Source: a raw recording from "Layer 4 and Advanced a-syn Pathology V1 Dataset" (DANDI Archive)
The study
Alpha-synuclein preformed fibrils, which seed Lewy-like aggregates, were injected into mouse primary visual cortex (V1). Neuronal calcium was then imaged in living mice, in layer 4 at 3-6 months and in another line at an advanced stage.

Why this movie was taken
It is one of many recordings, not chosen for its content, and may be uneventful. It is a spontaneous activity run in Scnn1a-Cre:GCaMP8s mouse 1778, 3 months after injection, 400 µm deep in V1; the file does not say whether this mouse got fibrils or was a control. Two-photon imaging shows GCaMP8s, mainly in layer 4 excitatory neurons; it brightens when they fire and does not label aggregates. Left: fluorescence, fixed contrast. Right: dF/F of the same field against each pixel's 30th percentile in this clip, black 0% to white +51%; fine speckle is noise and embossed edges are tissue motion. The clip covers 0 to 59.6 s in 150 frames, 0.4 s apart, each averaging 4 raw frames (10 per second), so fast events are blurred. It is an excerpt (raw frames 1150-1749 of 3000), resized, smoothed and rigidly aligned (shifts up to 12 px), which can leave streaked borders. Scale not recorded; the picture may be rotated or mirrored.

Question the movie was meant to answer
What spontaneous calcium activity, if any, do the labelled neurons in this field show over about a minute?

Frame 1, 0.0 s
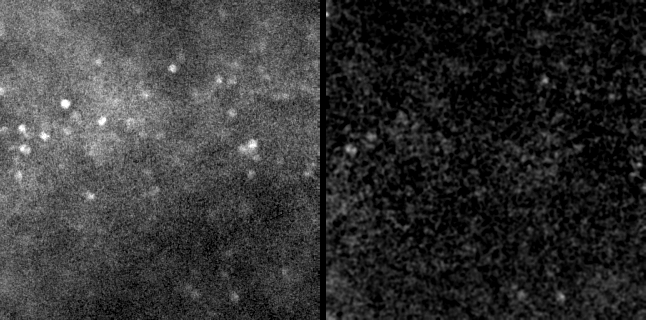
Layer 4 excitatory neurons of V1 are mostly near their resting calcium level as the clip opens, with only a handful slightly raised. These cells receive visual drive from the thalamus, excite each other locally and pass activity on, mainly to layer 2/3, while inhibitory neurons, not targeted by this label, hold them in check. When a neuron fires, calcium enters through voltage-gated channels and binds GCaMP8s, which brightens; pumps and exchangers then clear the calcium. The run probes ongoing activity, which probably reflects recurrent input and behavioural state. Synuclein aggregates could disturb that balance, but this mouse's treatment is not given, and one clip cannot show such an effect.

A few dozen somata at most stand out as compact spots against a diffuse haze, probably neuropil plus out-of-focus fluorescence. Several of the brightest barely register in dF/F, so their brightness is a steady baseline, from strong expression or persistently high resting calcium, rather than a transient now. Weak dF/F spots do coincide with a few labelled somata, including two in the cluster at one edge of the field and one far from it, consistent with small or decaying transients. The neuropil shows no clear field-wide rise, so no strong population event is under way.

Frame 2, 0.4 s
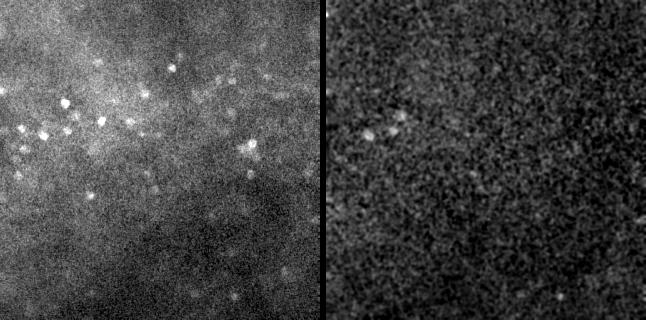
Activity within the edge cluster has shifted from one layer 4 neuron to a few of its neighbours. Three nearby somata now stand out in dF/F: one that was already weakly raised has brightened, one has grown from a faint trace, and a third was not distinguishable from noise before. Each probably fired one or more spikes, letting in calcium faster than pumps and exchangers could clear it. Shared recurrent or thalamic input could explain the near-coincidence, but 0.4 s averaging hides spike order and cannot show that they are connected.

The other raised soma in this cluster has fallen back almost to background, as has one farther away; GCaMP8s can decay this fast after a brief burst. The distant raised cell persists. dF/F is also slightly higher across much of the background, either a weak neuropil rise or a small brightness or focus shift. Axial motion could contribute to the mixed brightening and dimming, so one step cannot settle it.

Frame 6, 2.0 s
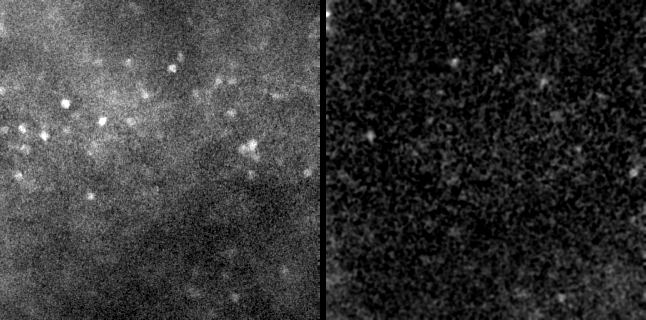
Spontaneous firing has moved on to different layer 4 neurons, in brief, staggered events rather than one shared burst. Of the three active cluster cells, two return close to baseline by about 1.6 s, while the third stays raised throughout, suggesting repeated spiking or slower calcium clearance. Meanwhile a mid-field soma brightens at 0.8 s and is back near baseline by 1.6 s, and another, in the dimmer part of the field, peaks at 1.2 s and is gone by 2.0 s. A soma at the opposite edge and one above the cluster rise by 1.6 s and remain visible at 2.0 s.

This scattered order probably reflects sparse recurrent and thalamic drive held in check by inhibition; it is not evidence of spread from cell to cell. Background dF/F lifts slightly around 0.8 s, then drops by 2.0 s. Neuropil input may contribute, but small tissue movement could produce this too, and could exaggerate some of the weaker somatic changes.

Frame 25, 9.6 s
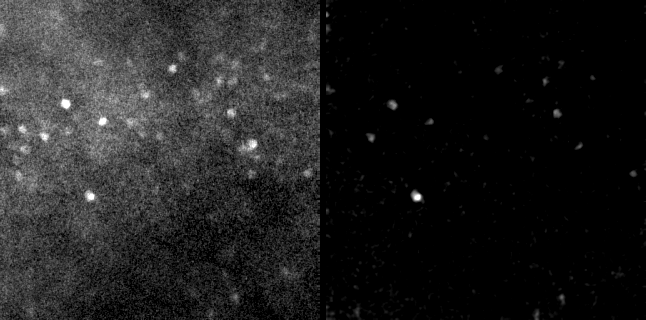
Layer 4 neurons keep firing in sparse, staggered episodes, some lasting seconds. The cluster soma still raised at 2.0 s brightens strongly by 3.2 s, stays high at 4.4 s and fades by 5.6 s. Since GCaMP8s can fall within about a second, this renewed rise suggests a further spike train rather than slow clearance alone. A mid-field soma fires twice, at 5.6 s and at 7.2-7.6 s, and is almost back to baseline between (6.8 s) and after (8.4 s), so these are separate bursts; its ring shape at 7.2 s fits cytoplasmic sensor around a dimmer nucleus. One of a bright pair is raised from about 5.2 to 8.4 s and strongest near 8.0 s, and a soma below the cluster, weakly raised at 8.4 s, is the strongest by 9.6 s.

Both of the brightest steady cells also show transients, together near 8.0 s, so their steady brightness did not mean they were silent.

Background dF/F rises at 3.2 s and by 9.6 s has dropped almost evenly across the field while the pattern of cells and tissue stays the same. That fits waning shared neuropil signal or a brightness change better than a focus shift. The somata do not follow it together, arguing against one synchronous burst.

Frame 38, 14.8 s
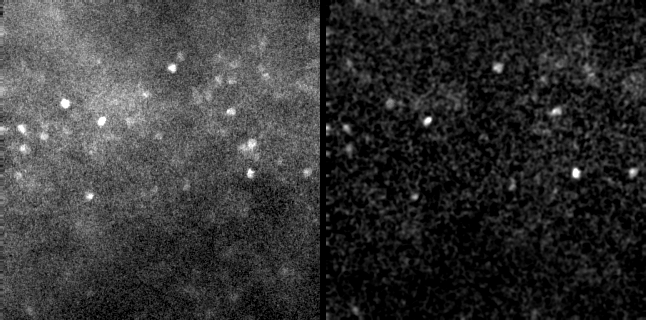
Layer 4 firing passes to a new set of neurons and builds, by 14.8 s, into the densest overlap so far. The soma below the cluster stays high until 10.4 s, then fades to baseline by 13.2 s as calcium is cleared. Meanwhile a distant soma peaks at 10.4 s, and a bright-baseline cell above the cluster peaks at 10.8-11.6 s before declining. By 13.2 s three well-separated somata are strong. One, the second bright-baseline cell, was already moderately raised at 11.6 s, peaks at 12.8 s and stays high to 14.8 s; another is brightest at 14.8 s, suggesting repeated spiking. From 14.4 s the distant soma returns and several more join, until about a dozen are raised together, two or three times the number at 13.6-14.0 s.

Shared input could recruit them, perhaps with a change in arousal, but most labelled cells show no comparable rise and onsets spread over more than a second. Background dF/F is elevated at 11.2 s, falls, then rises again by 14.0-14.8 s, with a diffuse patch beside one active soma. That local pattern fits neuropil activity. The brain also steps slightly sideways at about 14.0 s, but the aligned pattern of cells is unchanged, so the step does not explain the new transients.

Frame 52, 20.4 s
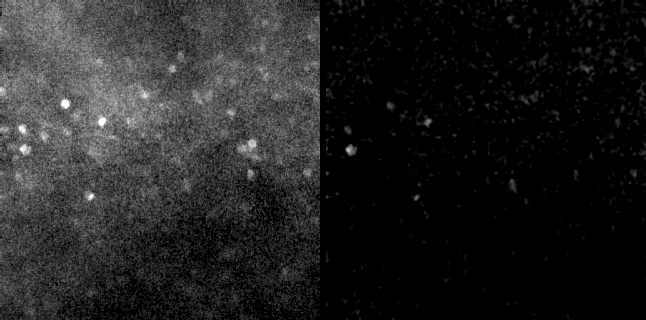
The overlapping group of layer 4 neurons holds until about 15.2-15.6 s and then disperses, after which single cells take brief turns. The strongest soma declines through 15.6-17.6 s, recovers at 19.6 s and is nearly gone by 20.4 s, while a distant one peaks at 15.2-15.6 s and loses its signal by 16.8 s. A mid-field soma rises at 16.0 s, peaks at 16.8 s and is mostly gone by 18.0 s. A bright-baseline cell then rises at 17.6 s, stays high to 18.8 s and decays. One soma near an edge fires strongly at 15.6 and again by 20.4 s, with a return close to baseline between and a smaller rise near 18.0 s, suggesting separate spike bursts.

Background dF/F swells at 16.4-16.8 s, mostly in the half of the field with the bright pair, just as several somata dim. That regional pattern favours shared dendritic and axonal input over an even brightness change. The drop at 20.4 s is different: it covers the whole field nearly evenly while cells and tissue keep their pattern, so waning neuropil signal or a brightness change fits better than movement. It lowers weak somatic signals with it, so it does not show that firing stopped; the edge soma rises against it, favouring a real transient.

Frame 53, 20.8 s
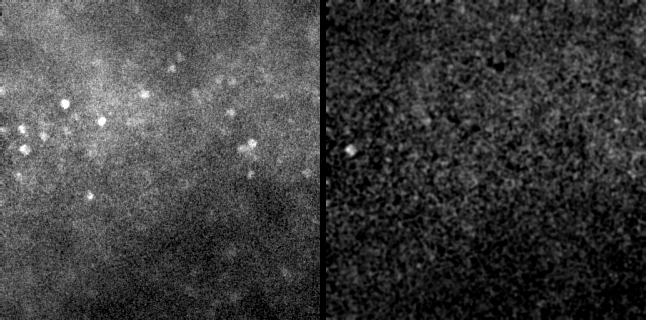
The haze around the layer 4 somata rebounds across the whole field within 0.4 s, while somatic firing barely changes. The rise is about 14% and similar everywhere, and cells and tissue keep their position and pattern, so it gives no sign that the imaging plane moved. Synchronous input to the dense dendrites and axons between the cells could brighten the neuropil this way, and a change in overall brightness could too. The bright pair's somata gain somewhat less than the haze around them, which leans toward neuropil without settling it.

One soma turns dark in dF/F although it is still visible in fluorescence. It stands out no less from its surroundings than at 20.4 s; its own calcium had already sunk to a low point, so the raised haze makes it look like a hole. Two other small somata become slightly easier to see, and a mid-field one looks like a faint ring, but these signals are near the noise.

The edge soma's dF/F stays high through both the drop and the rebound, so its calcium is still raised from the burst seen at 20.4 s, perhaps with added spikes. The weak signals in other somata disappear into the raised background.

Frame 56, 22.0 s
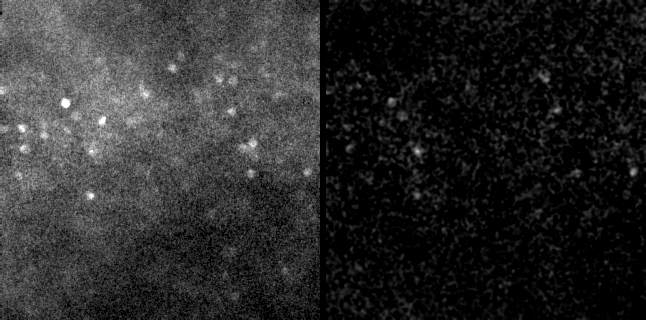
Layer 4 firing passes from the edge soma to a few well-separated neurons, still without a shared burst. The edge soma loses roughly 40% of its signal by 21.2 s, holds there at 21.6 s and is weak by 22.0 s, as calcium clears after its burst. A soma at the opposite edge, weak at 20.8 s, is strong at 21.2-21.6 s and declining at 22.0 s. One below the bright pair lags it, peaking at 21.6 s and losing about half its signal within 0.4 s, which fits a brief spike burst. By 22.0 s a soma between the cluster and mid-field has brightened in both fluorescence and dF/F, probably newly firing.

Two other somata show weak signals from 21.6 s; one becomes a partial ring, fitting cytoplasmic sensor around a dimmer nucleus.

Background dF/F falls sharply and evenly at 22.0 s with no change in the pattern of cells, so waning neuropil input or a brightness change is likelier than movement. The dark dF/F patches at a mid-field soma and at the bright pair, seen while the haze was high, close as it falls. They mark cells at a calcium low point against raised haze rather than a shifting plane. Somata that stay visible through the drop are the better evidence of firing.

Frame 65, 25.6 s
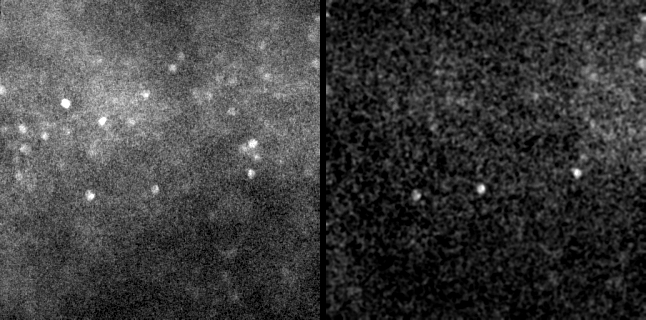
Layer 4 produces another concentrated set of overlapping transients, rivalling the group at 14.8-15.2 s, although most labelled cells again do not join. At 22.4 s dF/F drops almost to black across the field, somata included; the drop is even and cells keep their pattern, so a brightness change or a neuropil lull is likelier than silenced neurons. By 23.2 s five separated somata are strong over a still-dark background: two bright-baseline cells, the soma below the cluster, one of the bright pair and a mid-field cell. By 23.6 s the edge soma of the cluster has fired too and about a dozen cells are raised. That selectivity favours real firing. A brief shared input, perhaps linked to a change in arousal, could recruit them together, but this is a guess.

Their decays then diverge. One bright-baseline cell and the bright-pair cell largely fade by 24.0 s, the other bright-baseline cell by 24.4 s, while the soma below the cluster stays high through 25.2 s, suggesting sustained spiking, and weakens by 25.6 s. A second cluster soma and a soma above the bright pair peak at 24.4 s. At 25.6 s another mid-field cell and the soma below the pair are strong.

Background dF/F rises by 25.6 s, most toward one edge, a regional pattern that fits local neuropil activity.

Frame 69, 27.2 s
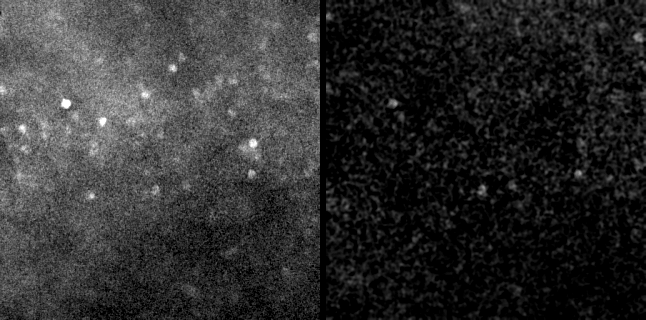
The 25.6 s group of active layer 4 neurons breaks up as one bright-baseline cell above the cluster takes over. That cell flares by 26.0 s, stays high at 26.4 s and is only weakly raised by 27.2 s, which fits a short spike burst followed by calcium clearance. The soma below the cluster has lost about half its signal by 26.0 s and is at baseline by 26.4 s. The one below the bright pair also drops by about half at 26.0 s but then holds a weak signal to 27.2 s, perhaps because it fires a few more spikes.

The mid-field cell weakens by 26.8 s, then rises modestly at 27.2 s beside a faint neighbour. Cells and tissue otherwise keep their pattern, so weak renewed firing is more likely than a shifted imaging plane, though the signal is close to noise. A soma near one edge, active around 24 s, appears again by 26.8 s and persists.

The regional background rise strengthens at 26.0 s without a matching rise in most nearby somata, then largely fades by 27.2 s; local neuropil input could produce this.

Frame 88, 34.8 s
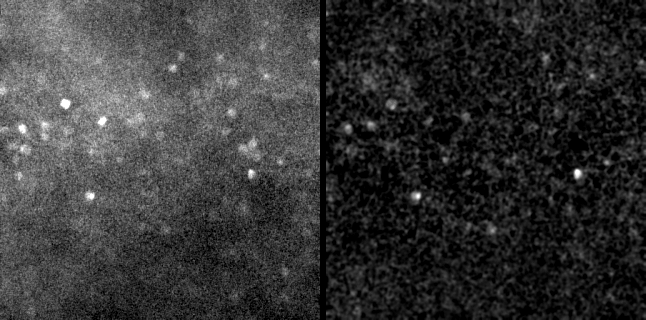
The soma below the bright pair dominates this interval with two separate episodes of firing. It climbs from weakly raised at 27.2 s to its first peak at 29.6 s. Calcium then clears to near background by 32.4 s, apart from a brief rise at 32.0 s, and the cell is strong again from 34.0 to 34.8 s, probably from a second spike train. Other layer 4 neurons take turns around it: the edge soma of the cluster is raised at 28.4-29.6 s, a neighbour of the bright-baseline cell at 29.6 s and a mid-field cell at 30.0-30.4 s. A cluster soma peaks at 31.2 s and fades, then is moderately raised again at 34.8 s beside another cluster cell, and both bright-baseline cells are briefly raised at 32.0 s. The soma below the cluster is newly strong by 34.8 s.

A diffuse patch above the cluster appears at 29.6 s and again, weaker, at 34.8 s, which may be local neuropil input. The near-black dF/F at 33.6 s spans the whole field evenly, but the soma below the bright pair stays clearly raised through it. A brightness change or neuropil lull is therefore likelier than silenced neurons, and cells show no shift. The upper bright-pair cell dims from 30.0 s and stays low to 34.8 s while its neighbours keep their pattern, so falling calcium is the likelier cause.

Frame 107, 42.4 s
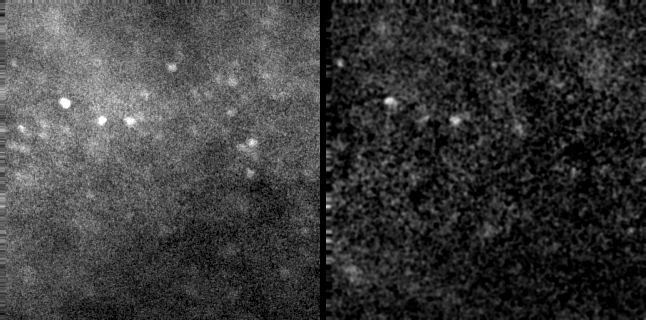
Layer 4 firing moves through several separate neurons before and while the brain shifts sideways. By 36.0 s the soma below the cluster has cleared its calcium, and by 36.4 s the one below the bright pair mostly has. The latter is raised again at 36.8-37.2 s and strongest at 40.4 s, staying up until about 41.6 s with a dip at 38.4-38.8 s, suggesting repeated spike bursts. One bright-baseline cell flares at 36.8-37.2 s and halves by 38.4 s, when the other, above the cluster, is strong and the edge soma of the cluster is at its peak. A distant soma stays high from 38.0 to 40.8 s, too long for one short burst, while another is strong only near 40.0-40.4 s. By 42.4 s a soma beside the bright-baseline cells has brightened clearly in fluorescence and dF/F.

Alignment borders from 40.0 s confirm abrupt lateral movement, perhaps as the mouse moved, so the streaks at the cluster are not activity. At 42.0-42.4 s the brain moves within the averaging time and the picture itself degrades, so the crescent of the cell above the cluster at 42.4 s is partly displacement. No shared burst accompanies the shift.

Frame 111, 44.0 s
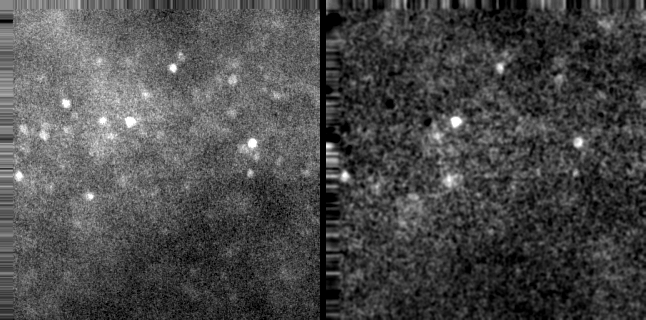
Several layer 4 neurons brighten in staggered order while the brain moves sideways and the imaging plane begins to change depth. The soma beside the bright-baseline cells, newly raised at 42.4 s, stays moderate until 43.2 s and is strongest at 43.6-44.0 s, which suggests further spiking. The soma below the bright pair flares at 42.8 s and is much weaker by 43.6 s, fitting a short burst, whereas a distant soma peaks at 43.2 s and declines more gradually. A soma at the edge below the cluster jumps from a faint ring to strong at 43.6 s, and the upper bright-pair cell follows at 44.0 s. These separate onsets argue against one synchronous burst.

The cell above the cluster loses its signal by 43.2 s. At 44.0 s it and its bright-baseline neighbour fall below their own baselines as the alignment borders reach their widest. Between 42.4 and 44.0 s the texture of the tissue between the cells also starts to differ from that of the first 40 s, even after alignment, so the plane is probably tilting or shifting in depth. Changes in single somata from here on need not be calcium. Diffuse patches nearby grow by 44.0 s and could be neuropil or out-of-focus cells.

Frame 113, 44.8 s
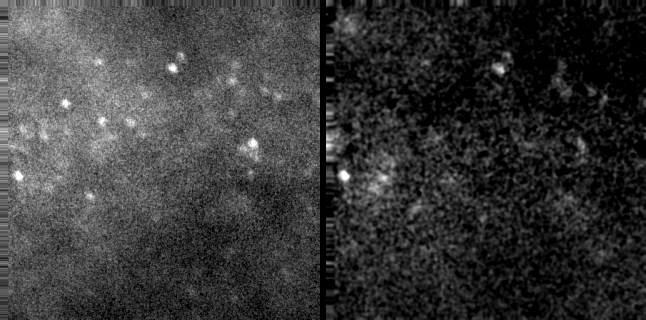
Signal falls quickly in the layer 4 soma beside the bright-baseline cells, while the edge soma below the cluster stays active. The first cell falls from its 44.0 s peak to slightly lower at 44.4 s and close to background dF/F by 44.8 s. Its spike train may have stopped, with calcium extrusion and fast GCaMP8s decay doing the rest, but the plane is moving and displacement may contribute. The edge soma remains strong in fluorescence and dF/F, so it is probably still firing. A distant soma peaks at 44.4 s with a ring-shaped neighbour and then weakens; that pair may share input or simply have moved in the plane.

A small soma on the side away from the cluster, with almost no visible cell body in the first 44 s, begins to appear at 44.4-44.8 s. Neurons coming into the plane would look like this, so new brightness is no longer proof of new firing.

The upper bright-pair cell stays bright in fluorescence but shrinks to a dF/F crescent, so displacement may exaggerate its decline. The alignment borders narrow and the two bright-baseline cells' dark dF/F spots become weaker. Background dF/F drops most on the side away from the cluster, while a diffuse patch beside the edge soma strengthens, perhaps local neuropil or out-of-focus cells.

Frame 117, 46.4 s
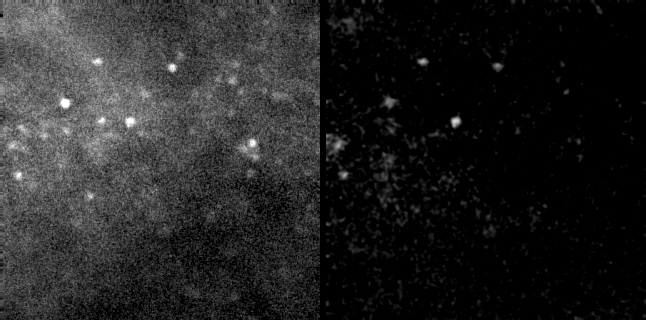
The soma beside the bright-baseline cells fires again together with the cell above the cluster, while the edge soma below the cluster declines slowly. The edge soma keeps most of its fluorescence to 46.4 s, so its calcium is still raised; much of its dF/F drop comes from the falling background. The soma beside the bright-baseline cells, quiet since 44.8 s, is faint at 45.6 s, brightens strongly by 46.0 s in fluorescence and dF/F and stays high at 46.4 s. The bright-baseline cell above the cluster also flares at 46.0 s, but its dF/F is already falling by 46.4 s. Their near-coincidence could reflect shared input or chance.

A soma above these cells, steadily faint for the first 44 s, steps up to more than twice its earlier contrast at 45.2 s and holds that level. It may have begun to fire, but a cell carried into the imaging plane would look the same, and the tissue texture around it has changed too.

The diffuse patch beside the edge soma fades by 46.0 s. Background dF/F collapses evenly at 46.4 s as the alignment borders narrow, so position or brightness changed; the somata that persist through it favour real transients in those already in view.

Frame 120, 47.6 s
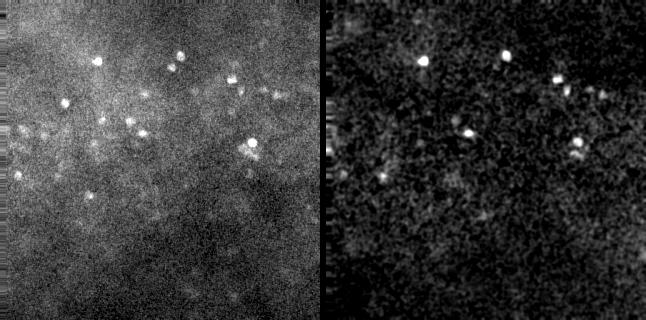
The field now shows its densest overlap of bright layer 4 somata, but the moving imaging plane probably contributes. Two adjacent somata on the side away from the cluster are faint at 46.8 s and strong by 47.2 s. A bright-pair soma farther along that side and its close partner rise over the same steps, while the cell on the cluster's side climbs from moderate to strong. About a dozen somata are clearly raised at 47.2-47.6 s, somewhat more than in the groups near 15 and 23.6 s. Near-coincident onsets could mean shared input, perhaps from a change in arousal. Yet several of these cells were barely visible during the first 44 s, and the tissue between the cells has also changed its texture, so cells entering the plane could brighten together without a burst.

Elsewhere brightness changes hands between neighbours: the soma beside the bright-baseline cells fades as the mid-field one next to it brightens, and another distant cell declines as its partner peaks at 47.6 s. The fading somata stay in place, so a sideways step does not explain this; unequal firing or a tilted plane could. The second partner's rise is the better candidate for firing, because it stands well above its level a second earlier. The cell above the cluster has lost its dF/F signal.

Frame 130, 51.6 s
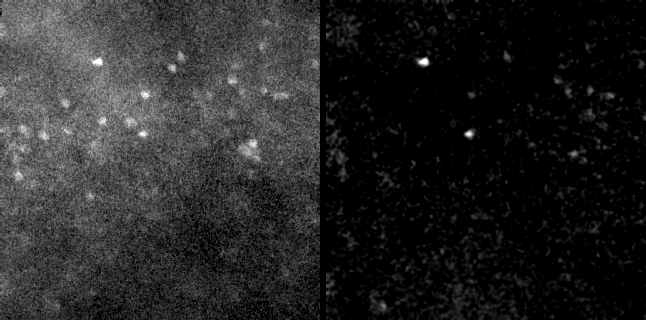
The dense group at 47.6 s loosens within about a second, and some members then fluctuate separately, which favours real calcium transients in those cells. Of the adjacent pair away from the cluster, both fade gradually to 49.2 s, the larger alone is strong again at 49.6 s, both are strong at 50.8 s, and both are weak by 51.6 s. So they do not always fire together. The bright-pair soma beyond them has lost half its dF/F by 48.4 s. Of the two mid-field neighbours, one fades to 49.2 s as the other, beside the bright-baseline cells, rises at 48.8 s; both are strong at 49.6 s. The latter has nearly cleared by 50.8 s, while its partner stays bright. This overlap weakens any idea of a fixed alternation.

Brain movement smears all somata in the same direction at 50.4 s, so their dimming then is not firing stopping. The cell on the cluster's side dims and recovers with that smear, so its recovery need not mean renewed spiking. A diffuse patch at 49.6-50.4 s may be neuropil input.

The alignment borders largely vanish by 51.6 s, yet the earlier picture does not return: the bright-baseline cell above the cluster has lost about half its fluorescence, and several early somata are gone. The plane has therefore settled at a different depth or tilt, and the evenly dark dF/F at 51.6 s adds no evidence of silence.

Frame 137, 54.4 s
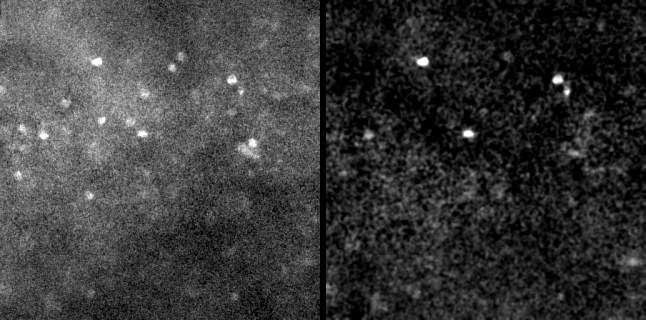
Two somata stay bright for seconds, but persistent brightness alone does not show that they keep firing; the adjacent pair away from the cluster gives clearer transients. The cell on the cluster's side and the active mid-field soma are strong at every step, even at 52.0 s when background dF/F is nearly black. Both were faint for the first 44 s and brightened while the imaging plane changed. Their dF/F is measured mostly against that faint period, so cells with steadily bright sensor that have come into the plane would look the same. Repeated spiking remains possible.

The adjacent pair is faint at 52.0 s and raised together by 52.4 s. The larger cell then strengthens, while its smaller neighbour weakens by 53.2-54.0 s and recovers at 54.4 s. This suggests shared input with partly separate spiking, though they could overlap by chance. A cluster soma visible since the start rises at 52.0-52.8 s and again at 54.0-54.4 s in fluorescence and dF/F, which fits two short bursts.

Background dF/F recovers unevenly by 54.4 s, mostly away from the active somata, and neuropil input could explain it. A diffuse patch near the far edge persists from 52.8 s, perhaps neuropil or an out-of-focus cell.

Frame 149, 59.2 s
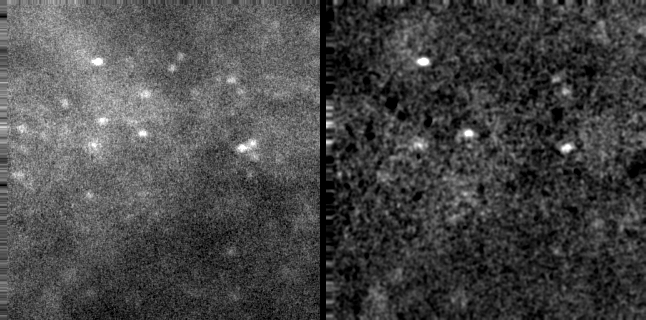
One neuron stays bright throughout while others show separate, better-defined transients. The cell on the cluster's side is strong at every step to 59.2 s. Its signal sits at or near the display ceiling and it became bright as the imaging plane changed, so continued spiking cannot be told from a steadily bright cell now in view. The active mid-field soma is less continuous: it dips at 56.0 s as its neighbour flares, partly recovers by 56.4 s, weakens at 57.2-57.6 s and is strong again from 58.4 s. The neighbour has faded by 57.6 s, fitting a brief burst.

The adjacent pair away from the cluster stays raised until 56.8 s, dims by 57.6 s, lifts briefly at 58.0 s and is weaker by 59.2 s. In the group beyond it, the lower bright-pair soma nearly doubles its contrast by 58.0 s and is still high at 59.2 s. Its fluorescence had been steady before that, through the change of plane, so this is probably new firing. A close neighbour brightens with it briefly at 58.0 s, while the upper pair cell stays near baseline.

Alignment borders return at 59.2 s, so the brain has shifted again; the diffuse soma appearing mid-field then, with raised background, could be displacement rather than spiking.

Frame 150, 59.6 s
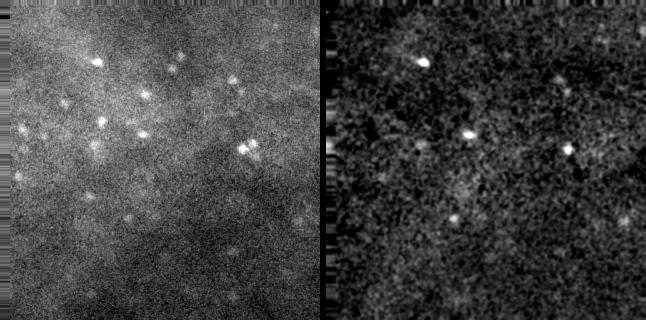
Three layer 4 somata remain bright as the clip ends: the persistent cell on the cluster's side, the active mid-field soma and the newly raised soma in the far group. The last is the best evidence of current firing, because its contrast was steady until it nearly doubled about 1.6 s earlier. The first two may be spiking, or may simply be bright cells that the changed plane now includes. The diffuse mid-field soma fades toward background as the alignment borders widen. That fits the suspected displacement, though a brief transient ending is also possible. Two faint, well-separated somata newly stand out in dF/F. Either could be starting to fire, but the brain is still shifting and no later frame can confirm it.

Over the minute, then, this field shows sparse, mostly staggered firing, with occasional overlapping groups and some cells active for seconds. No convincing field-wide synchronous somatic event appears, and activity after about 44 s has to be read against a changed imaging plane. Recurrent and thalamic drive limited by inhibition could produce the sparse pattern, but the clip cannot link it to synuclein pathology.

